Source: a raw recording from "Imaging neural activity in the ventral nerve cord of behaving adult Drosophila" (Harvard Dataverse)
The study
The authors open the dorsal thorax of adult flies to reach the nerve cord and neck connective, and record calcium signals by two-photon microscopy while the tethered fly moves its legs on a floating ball. Earlier work showed that artificially activating MDNs makes flies walk backwards; their natural activity was unknown.

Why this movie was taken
It is one whole trial of many in MDN > GCaMP6s, tdTomato females, not chosen for its content. Left: x-z cross-section of the neck connective (0.145 µm/px horizontally; vertical is depth, scale unknown, spots elongated by the optics). Cyan is GCaMP6s (calcium), red is tdTomato (activity-independent), white is both; changes shared by both suggest tissue motion. Spots are not individually identified, and fly left/right is unrecorded. Right: simultaneous infrared side view; yellow is a computed tint on pixels that moved, including the ball. It is black where video is missing (video covers 1.0-289.5 s). 300 frames, 0.968 s apart; each neural frame averages 2 scans, smoothed, without added motion correction. One behaviour snapshot per frame, so steps and walking direction are not resolved. No air puff registered; no control group.

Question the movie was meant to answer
Does calcium in these axons change over the trial, and how do any changes relate in time to the fly's movements?

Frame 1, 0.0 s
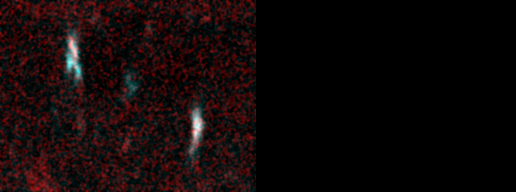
Moonwalker Descending Neurons carry commands from the brain to the leg circuits of the ventral nerve cord. Earlier work described four MDNs, two per side, with cell bodies in the brain and axons running through the neck connective; forcing them to fire makes a fly walk backwards. This trial asks when they fire on their own. Spikes arriving in the neck should open voltage-gated calcium channels in the axon membrane, and GCaMP6s brightens as it binds the calcium that enters. Its slow decay blurs spikes into second-scale transients, while tdTomato reports only how much axon lies in the scanned plane.

Here the connective is cut across, and two strong axon profiles stand about 18 µm apart from side to side, probably the bundles of the two sides. One carries both fluorophores fairly evenly. In the other, GCaMP6s dominates the deeper or shallower half and tdTomato the opposite end, perhaps because two neighbouring axons differ in expression or calcium. A faint, mainly GCaMP6s profile between them may be another labelled fibre.

The axons therefore show detectable GCaMP6s at the outset, but one frame cannot separate resting fluorescence from firing. The fly's behaviour is unknown, because video has not started.

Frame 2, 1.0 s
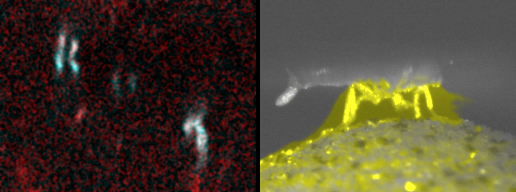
The neck connective is probably shifting sideways, carrying the MDN axons with it, rather than the axons gaining calcium. The axon profile that was single a second ago now appears as two parallel copies about 2 µm apart, the faint central profile has doubled by a slightly larger distance, and the opposite bundle has become hooked. tdTomato splits along with GCaMP6s in the strong profiles, and each frame averages two scans, so displacement between or during scans explains this better than newly active axons.

Both copies keep tdTomato at one depth and GCaMP6s at the other. That supports a stable difference along the profile, though not necessarily the two axons suggested earlier.

The fly is now visible and probably driving the ball. All its legs move, motion fills the space they sweep, and the ball's surface moves beneath them while the rest of the background stays still. Leg contractions transmitted through the thorax could therefore be pulling on the connective.

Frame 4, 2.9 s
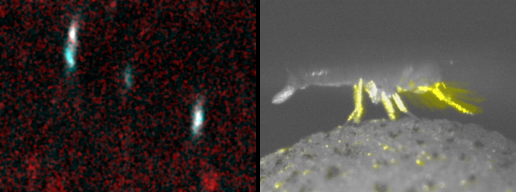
The fly probably moves from walking into grooming or leg rubbing, and its nerve cord steadies as it does. Motion over the ball fades by 2.9 s and several legs stay planted, while legs at one end of the body come off the ball and sweep the air, leaving a fan of positions. Their target cannot be seen, so grooming is a guess.

The MDN axons return to one place each. The far bundle is still kinked at 1.9 s but straight by 2.9 s, and the doubled and central profiles merge into one apiece. This supports displacement over newly active axons. Supporting legs that push less against the ball probably strain the thorax and connective less, even while the free legs move quickly.

The doubled profile keeps its tdTomato-rich and GCaMP6s-rich ends, again suggesting a stable difference. No clear GCaMP6s rise independent of tdTomato accompanies the change in behaviour. The brightness shifts between frames are probably overlapping copies of the axon, though modest calcium changes could be hidden beneath them.

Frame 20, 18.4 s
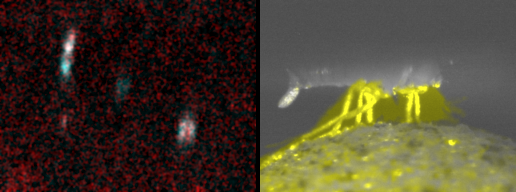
The MDN axons lose calcium before the fly settles, then regain it as the fly starts to move again. Summed over each bundle, GCaMP6s falls about two- to threefold between 2.9 and 6.8 s, through leg rubbing and a return to driving the ball. It stays low while the fly drives legs and ball at 7.7 s and while it stands nearly still at 10.7 and 13.6 s. It starts upward at 14.5 s, when legs and ball move again, and by 18.4 s it has roughly doubled in both bundles. Both low driving and rising driving are seen, so leg movement alone does not set the level.

Doubling returns at 5.8 and 15.5 s during movement, supporting strain on the connective. But single, steady profiles at rest still show the low ratio, which displacement alone explains poorly. The 2.9 s note probably underrated calcium: that frame caught a raised level that was already decaying.

The GCaMP6s-rich end persists throughout, so that difference is stable beneath the shared change. Faint tdTomato profiles appearing at 13.6 s probably mean other tissue has drifted into the plane.

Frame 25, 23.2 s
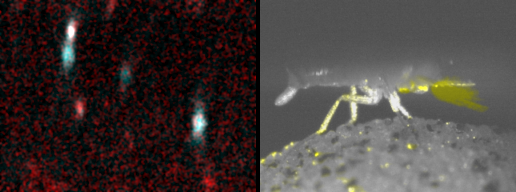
The MDN axons keep gaining calcium as the fly moves and hold it at least briefly after the ball stops. Summed over each bundle, GCaMP6s rises about 1.5-fold on both sides between 18.4 and 22.3-23.2 s while tdTomato does not rise, so a real calcium gain explains it better than changing axon overlap. The far bundle changes most visibly, from nearly balanced at 18.4 s to GCaMP6s-rich from 21.3 s.

The fly drives its legs and the ball until 22.3 s, with less ball motion at 21.3 s. By 23.2 s the ball is almost still and several legs are planted, while leg movement at one end sweeps the air, as at 2.9 s, perhaps in grooming. The raised ratio there could reflect continued MDN firing or slow GCaMP6s decay after the preceding bout; one frame cannot tell.

The axons fork or kink at 21.3 and 22.3 s, then straighten as support stops pushing, again consistent with strain. A tdTomato-rich profile strengthens below one bundle without matching GCaMP6s, probably tissue drifting into the plane.

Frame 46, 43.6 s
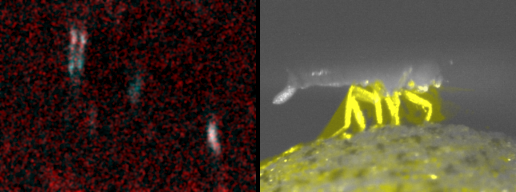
The MDN axons lose calcium while the fly stands and sweeps its free legs, then regain part of it when the fly drives the ball again. GCaMP6s falls steadily in both strong bundles from 23.2 s, halving in about 3-4 s and reaching a low level by 30-32 s, although the sweeping continues over a still ball. GCaMP6s itself decays over about 1 s in other fly descending neurons (PMC9605690), so firing probably tapered off after the bout rather than stopping at once. Sustained firing for grooming is unlikely, since the sweeping outlasts the signal. By 32.9 s both bundles are tdTomato-rich and mostly single, so displacement is a poor explanation.

The legs and ball move again from 33.9 s. GCaMP6s lags at first, climbs from 35.8 s and peaks at 36.8-38.7 s, then sags by about a third through 40.7 s and only partly recovers by 43.6 s, although the driving continues. MDN calcium thus appears to track ball-driving bouts, but not simply their vigour; direction is unresolved.

Doubling returns with walking, and the bundles shift unequally by 43.6 s, suggesting that the connective deforms. The dimming of tdTomato at 30.0 s, when the far bundle doubles, is probably displacement.

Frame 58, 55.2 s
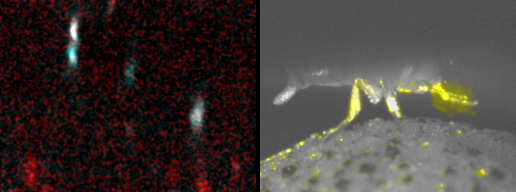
The MDN axons probably gain calcium around the end of a walking bout, lose some while the fly stands, then gain again in the next bout. The fly is still driving the ball at 45.5 s, with GCaMP6s modest relative to tdTomato, but it stands almost motionless at 47.4 s with both strong profiles GCaMP6s-rich. Decay from the 45.5 s level cannot explain that rise, so calcium must have entered late in the bout or as the fly stopped, unless displacement hid it. By 49.4 s the ratio has slipped, clearest in the far bundle, although the fly remains still.

Legs move again by 51.3 s; at 53.3 s the ball is turning fast and the far bundle is GCaMP6s-rich once more. By 55.2 s the ball is nearly still, two legs reach beyond the body and sweep the air, probably rubbing, and the far bundle is near balance while the other stays strong.

The 43.6 s link to ball-driving bouts was therefore too simple: stopping may matter too. The far bundle's doubling at 51.3 s again fits strain.

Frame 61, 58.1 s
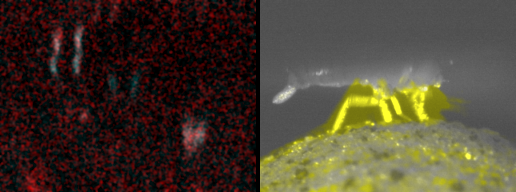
The MDN axons on both sides lose calcium as the fly leaves its leg rubbing and returns to driving the ball. The far bundle is near balance at 55.2 s and already tdTomato-rich at 57.1 s, while still a single profile, so its decline precedes the large displacement. The other bundle keeps its GCaMP6s-rich end through 57.1 s, yet its total GCaMP6s, counted over both copies when it doubles, has fallen by half by 58.1 s. Waning firing after the 53.3 s rise, blurred by GCaMP6s decay, could explain both falls.

The fly lowers its free legs and moves the ball at 56.2 s, partly returns to the extended posture at 57.1 s, then drives legs and ball vigorously by 58.1 s. The connective is then strained strongly: one bundle and the central profile each double by about 3 µm, and the far bundle broadens. Renewed movement brings no visible calcium rise yet, so any MDN recruitment either lags movement onset or depends on something other than vigour, perhaps direction.

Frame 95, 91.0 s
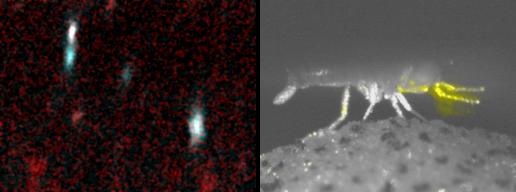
The MDN axons on both sides take in calcium together in two long episodes that leg movement alone does not explain. The first begins at about 62 s, during ball driving after a brief pause: GCaMP6s more than triples from its 59-60 s level and peaks at 63-64 s as the fly stops. It then falls by about half while the fly stands still, before driving resumes at 68.7 s, and remains modest through vigorous driving. It is lowest at 76.5-80.4 s, with the ball nearly still. The second rise starts with movement at 81-82 s, reaches about eight times that floor in one bundle by 86 s, dips at 88 s, and is high again at 91.0 s, as planted legs support others sweeping the air, probably in rubbing.

The still fly thus shows both high and low calcium. The lows and highs at 80.4 and 91.0 s come from single profiles, and the faint central fibre does not follow either, so displacement or general signal change explains them poorly. A shared descending command is likelier, perhaps tied to direction or bout transitions, which remain unresolved.

At 80.4 s both ends of the uneven bundle have dimmed in GCaMP6s, but one end still carries over twice as much per tdTomato as the other. The difference is therefore probably fixed, in expression or optics, rather than calcium.

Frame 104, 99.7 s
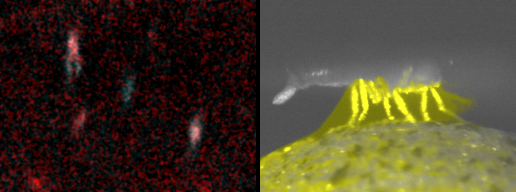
The MDN axons on both sides lose calcium together over several seconds, even as the fly drives the ball harder. GCaMP6s starts down by 92.9 s, when the legs and ball are moving again, continues down at 94.9 s, when the fly pauses with almost every leg planted, and goes on falling through vigorous movement. Both bundles take about 7 s to halve and are tdTomato-rich by 99.7 s.

GCaMP6s decays over about 1 s in other fly descending neurons (PMC9605690), so the sensor alone is too fast to explain so slow a fall. MDNs probably kept firing at a declining rate through the start of this bout. Strain splits or forks profiles at 93.9 and 98.8 s, but the single far profiles at 94.9 and 99.7 s and the persisting central GCaMP6s argue against displacement or general signal loss.

Unlike at 85.2 s, vigorous movement here accompanies falling and then low calcium, so MDNs probably follow something more specific, perhaps walking direction, which remains unresolved.

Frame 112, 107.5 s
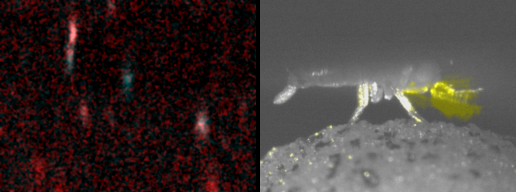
The MDN axons stay at low calcium, sinking a little further, through a sustained walking bout and the switch into leg rubbing. Both strong profiles remain tdTomato-rich or near balance while the fly drives legs and ball until 104.6 s. They are no richer in GCaMP6s at 106.5 and 107.5 s, when the ball is nearly still, supporting legs are planted and free legs sweep the air. The slight whitening of the far bundle at 102.6 and 106.5 s is no larger than its frame-to-frame flicker.

At 91.0 s the same posture accompanied high calcium, so rubbing itself probably does not recruit MDNs. Nor does every stop, which narrows the 55.2 s suggestion: some feature of particular bouts, perhaps direction, may matter more.

Walking strains the connective unevenly: at 103.6 s the far bundle doubles by about 2.5 µm while the other stays single. Both are single again once the ball slows, and the central profile keeps its GCaMP6s, so neither displacement nor general signal loss readily explains the low ratio.

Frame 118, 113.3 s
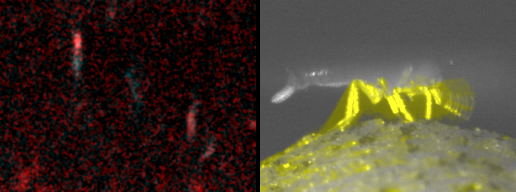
The MDN axons probably stay at low calcium as the fly switches from leg rubbing to driving the ball. Supporting legs stay planted through 108.4 s. At 109.4 s a free leg bends down while the ball begins to move, and by 110.4 s all visible legs are working hard, as they still are at 113.3 s. Both strong bundles remain tdTomato-rich overall; the far one is, if anything, poorer in GCaMP6s than at 107.5 s.

GCaMP6s normally brightens within a fraction of a second of firing, so about three seconds of vigorous movement without a rise makes sensor lag a poor explanation. MDNs are probably weakly recruited in this bout, as would fit forward walking, though direction is unresolved.

Strain returns as the ball starts: one bundle doubles by about 1.6 µm at 109.4 s, and the far bundle is split at 113.3 s. The central profile smears and fades but keeps its GCaMP6s; displacement could still mask small calcium changes.

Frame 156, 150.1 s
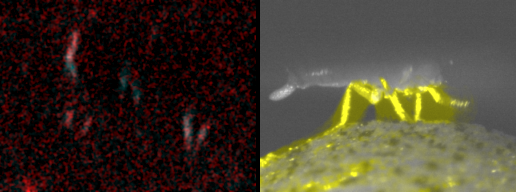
The MDN axons on both sides take in calcium together in two episodes, ending the low period. The first is abrupt. GCaMP6s stays low through driving and a momentary pause at 116.2 s, then more than triples in both bundles by 117.1 s as all legs resume. It climbs to a peak near 121 s, with the ball moving more slowly and a leg sweeping the air. It has fallen by half by 124-125 s, around the time the fly stops, and is low by 125.9 s.

The second and smaller one begins at 132.6 s, as the vigorous bout of 131.7 s ends. In the far bundle it roughly doubles and levels off within a few seconds. In the other bundle it keeps building to 138.4 s, while the fly stands with only a leg tip moving, and both then decline before the fly moves. Calcium thus goes on entering after the stop, without stepping, and neither stopping nor restarting marks both rises. The changes fit a shared, intermittent descending command; direction remains unresolved.

By 150.1 s renewed driving accompanies low calcium and probably strains the connective: the far bundle and the central profile each double by about 2 µm, and the other bundle bends.

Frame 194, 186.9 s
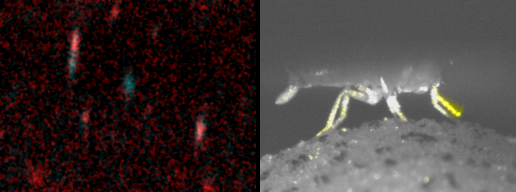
The MDN axons on both sides take in calcium together, probably through strong firing, giving the clearest episode so far. Both strong bundles stay near balance or tdTomato-rich through leg rubbing at 155.9 and 162.7 s, reach a very low level near 163-165 s, and recover only slightly during vigorous driving at 168.5 s. GCaMP6s then surges between 172.3 and 174.3 s, as ball motion briefly dips and resumes. It ends several times brighter than at 168.5 s in both bundles, far beyond the change in tdTomato. The central profile does not join in, so displacement or a general signal gain explains this poorly, and that fibre probably does not share the command.

Calcium holds a plateau for about 7 s while the fly keeps driving the ball, and is still high at 181.1 s, when the ball is almost still and free legs sweep the air. It then halves within 2 s and goes on falling as the fly drives the ball again near 184 s, reaching a low level by 186.9 s with the fly nearly motionless. Since the signal can fall this fast, the plateau means MDNs kept firing.

Neither vigour nor rubbing alone sets this activity. Backward walking is a plausible trigger, but direction is unresolved.

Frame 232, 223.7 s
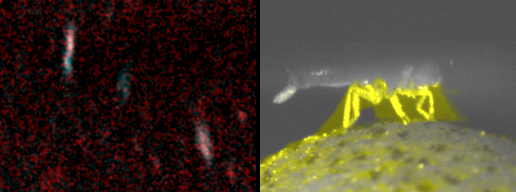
The MDN axons on both sides take in calcium together again, and this time it builds while the fly stands still. Both strong bundles stay tdTomato-rich through vigorous driving at 192.7 and 199.5 s and free-leg sweeping over a still ball at 205.3 s, and are low or near balance during lighter driving at 211.1 s. GCaMP6s starts up as the ball stops at 212 s and climbs for about 6 s with every visible leg planted, ending about threefold higher by 217.9 s in single, steady profiles. The central profile again does not join in, so a shared command explains this far better than displacement.

Decay of an earlier burst cannot make calcium climb, so MDNs probably fired throughout this pause. Such firing either stays below what stepping requires or meets leg circuits that are being held still. It could prepare the next bout: a single supporting leg starts moving at 217.9 s, and the legs and ball follow within a second while calcium is at its peak. Other still moments, at 186.9 and 205.3 s, were low, so stillness alone is not enough.

By 223.7 s calcium has fallen to less than half its peak despite vigorous driving, as decay after reduced firing would produce. Strain probably tilts the far bundle there and doubles it by about 1.6 µm at 199.5 s.

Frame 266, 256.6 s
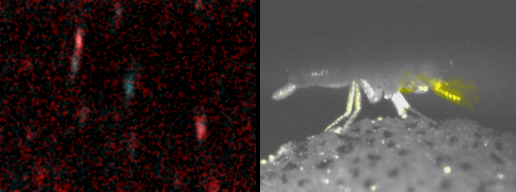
The MDN axons on both sides take in calcium together a third time, first as the fly stops and then further while it stands. GCaMP6s stays low while the fly drives the ball at 229.5 and 234.3 s. It starts up as driving fades at 236 s and has more than doubled by 237.2 s, when the ball comes to rest. It eases slightly by 240.1 s, with every visible leg planted, then climbs again through 243.9 s before any leg moves. It peaks at 245.9 s, as legs and ball move and a leg sweeps the air. Decay cannot produce that second climb, so more calcium entered in a motionless fly, as in the pause before 217.9 s.

The central profile again does not join in. Strain splits one bundle at 245.9 s, but displacement explains a two-sided GCaMP6s gain in a still fly poorly.

By 250.8 s the level has fallen during continued driving, and by 256.6 s both bundles are strongly tdTomato-rich while free legs sweep over a still ball. This again separates MDN activity from vigour and probable rubbing. A state of readiness around stopping and restarting, or a brief backward phase there, would fit, but direction is unresolved.

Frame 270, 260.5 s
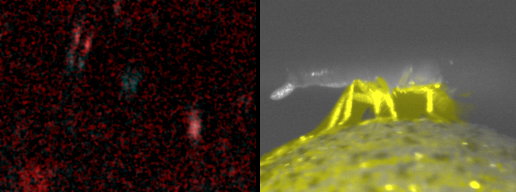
The MDN axons are at their lowest calcium as the fly leaves leg rubbing and starts driving the ball, and gain little with the launch. The free legs still sweep over a still ball at 257.5 s. At 258.5 s the supporting legs begin to work, by 259.5 s the free legs are lowered, and by 260.5 s all visible legs drive the ball hard. Both strong bundles remain tdTomato-rich overall. GCaMP6s has edged up from its floor in both by 260.5 s, perhaps the start of a rise, but it is still far below the 245.9 s level.

GCaMP6s would normally report strong firing within the roughly two seconds since movement began, so this restart, like that at 109.4 s, probably recruits MDNs weakly. Restarting alone is therefore not the trigger; a particular kind of bout, perhaps backward, remains possible.

The launch strains the connective sharply: at 259.5 s all three profiles double by about 3-4 µm in the fluorophores they carry. This shared shift indicates displacement, though the split signal could hide small calcium changes.

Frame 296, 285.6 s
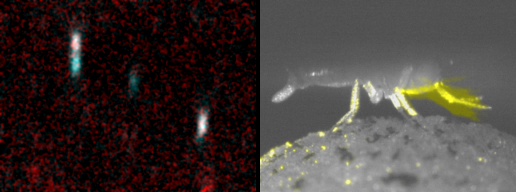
The MDN axons on both sides take in calcium twice more, each time as ball driving ends. GCaMP6s climbs from its floor as the bout slows at 261-262 s and is several-fold higher at 264.3 s in both single bundles, with the fly almost motionless. It then holds a moderate level for about 15 s, easing while the fly stands and flickering through movement at 269.2 and 273.0 s and possible leg rubbing at 276.9 s. It fades as the fly starts driving again and is low by 281.8 s. It rises again as driving slows at 283.6-284.6 s, and by 285.6 s is high in one bundle and moderate in the far one, as free legs sweep over a nearly still ball.

The central profile stays faint, so neither rise looks like a general signal gain. Steadier tissue may sharpen both fluorophores at rest, but explains the ratio change poorly.

These rises resemble those at 212 and 237 s, favouring a command late in some bouts or at some stops, perhaps a brief backward phase. The 260.5 s note holds only for the launch: that bout did accompany a later MDN rise. Low still moments, as at 186.9 s, show that stopping alone is not enough; direction remains unresolved.

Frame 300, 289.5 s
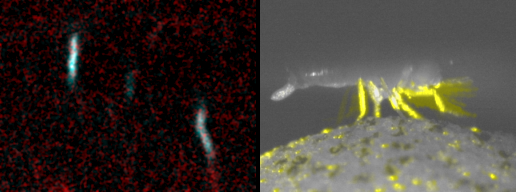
The MDN axons on both sides keep calcium high while the fly rubs its legs, and gain no more when it returns to driving the ball. The free legs sweep over a nearly still ball through 287.6 s, and summed GCaMP6s creeps up in both bundles to a peak there. The supporting legs and ball start moving at 288.5 s. Total GCaMP6s is then lower, and it is no higher in either bundle at 289.5 s than at 287.6 s.

The profiles look richer in GCaMP6s at 289.5 s, but strain bends and lengthens the far bundle, so a change in axon overlap explains the look better than new calcium. The launch therefore resembles those at 109.4 and 258.5 s in bringing no immediate rise, although here it starts from a high level. The central profile stays faint.

The high level during sweeping, like that at 91.0 s, contrasts with the low level in the same posture at 107.5 and 256.6 s. Rubbing therefore coincides with either state, and what came before it probably matters more; direction remains unresolved.

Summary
MDN axons carry commands from the brain through the neck connective to leg circuits. Firing should let calcium into the axons and raise GCaMP6s relative to tdTomato. Two strong axon bundles about 18 µm apart, probably one per side, rose and fell together almost throughout (correlation 0.94), while the fly alternated between driving the ball, standing, and sweeping free legs, probably in rubbing.

Calcium was raised at the start and fell by 7 s. Further rises peaked near 22, 38, 47-53, 64, 86-91, 121 and 138 s. The largest, at 174-181 s, rose within about 2 s and halved within 2 s of its end. Others peaked at 218-220 and 246 s, a moderate level lasted from about 264 to 279 s, and a last rise peaked near 287.5 s. The lowest levels came near 77-80, 163-165 and 257-259 s. Some falls were slow, with a half-time of about 7 s after 92 s, which suggests firing that tapered rather than stopped.

Leg work probably strained the connective, doubling profiles by about 1.5-4 µm in both fluorophores. That blurs small changes, but it cannot explain large two-sided changes in a motionless fly. Both bundles probably receive a shared, intermittent command. In other work MDNs are coupled by gap junctions and fire synchronously (PMC13001486), which could also keep the sides together.

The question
Partly answered. Calcium in these axons very probably changes: GCaMP6s rises severalfold on both sides, with much smaller tdTomato changes and no matching gain in the central profile.

The relation to movement is loose. Average GCaMP6s is the same when the fly is still as when it drives the ball. High calcium accompanies driving (174-180 s), stillness (213-218, 237-244 s) and sweeping (91, 285-288 s). Low calcium accompanies driving (99.7, 281.8 s), stillness (77-80, 187-190 s) and sweeping (107.5, 256.6 s). About half the rises begin as a bout ends (46, 132, 212, 237, 262, 284 s); others begin during driving or as movement starts (14, 36, 62, 82, 117, 173 s). Many stops and restarts bring no rise. Vigour, stopping, restarting or rubbing alone therefore does not set it. MDNs are needed for backward walking at an obstacle (PMC7710706), so backward phases would fit some rises, but direction is unresolved. Spontaneous backward walking is brief in other tethered flies (PMC9605690), and calcium that climbs in a motionless fly needs another explanation. One trial with sparse behaviour snapshots cannot establish timing or cause.

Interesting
1. Calcium climbed for about 6 s in a motionless fly before the restart at 218 s, and again from 240 to 244 s before the restart at 245 s. MDNs might fire below the level that triggers stepping, hold a halt, or prepare a restart. I am fairly confident of the rise, but not of its role. Aligning calcium to ball rotation over many trials, then silencing MDNs during pauses, would test this.

2. The central profile kept faint GCaMP6s with little tdTomato and was uncorrelated with the two bundles. It may be another descending or ascending neuron labelled by the line. I am fairly confident it behaves differently, but unsure of its identity. Sparse labelling and tracing, with separate recordings, could identify it.

3. One bundle kept GCaMP6s and tdTomato weighted to opposite depths, at high calcium and at the lowest. That points to a fixed difference, perhaps two neighbouring axons with different expression, rather than different firing; an optical offset is less likely because the other bundle often lacks it. Confidence is low to moderate. Multicolour labelling of single axons, and imaging with firing blocked, would separate expression from activity.

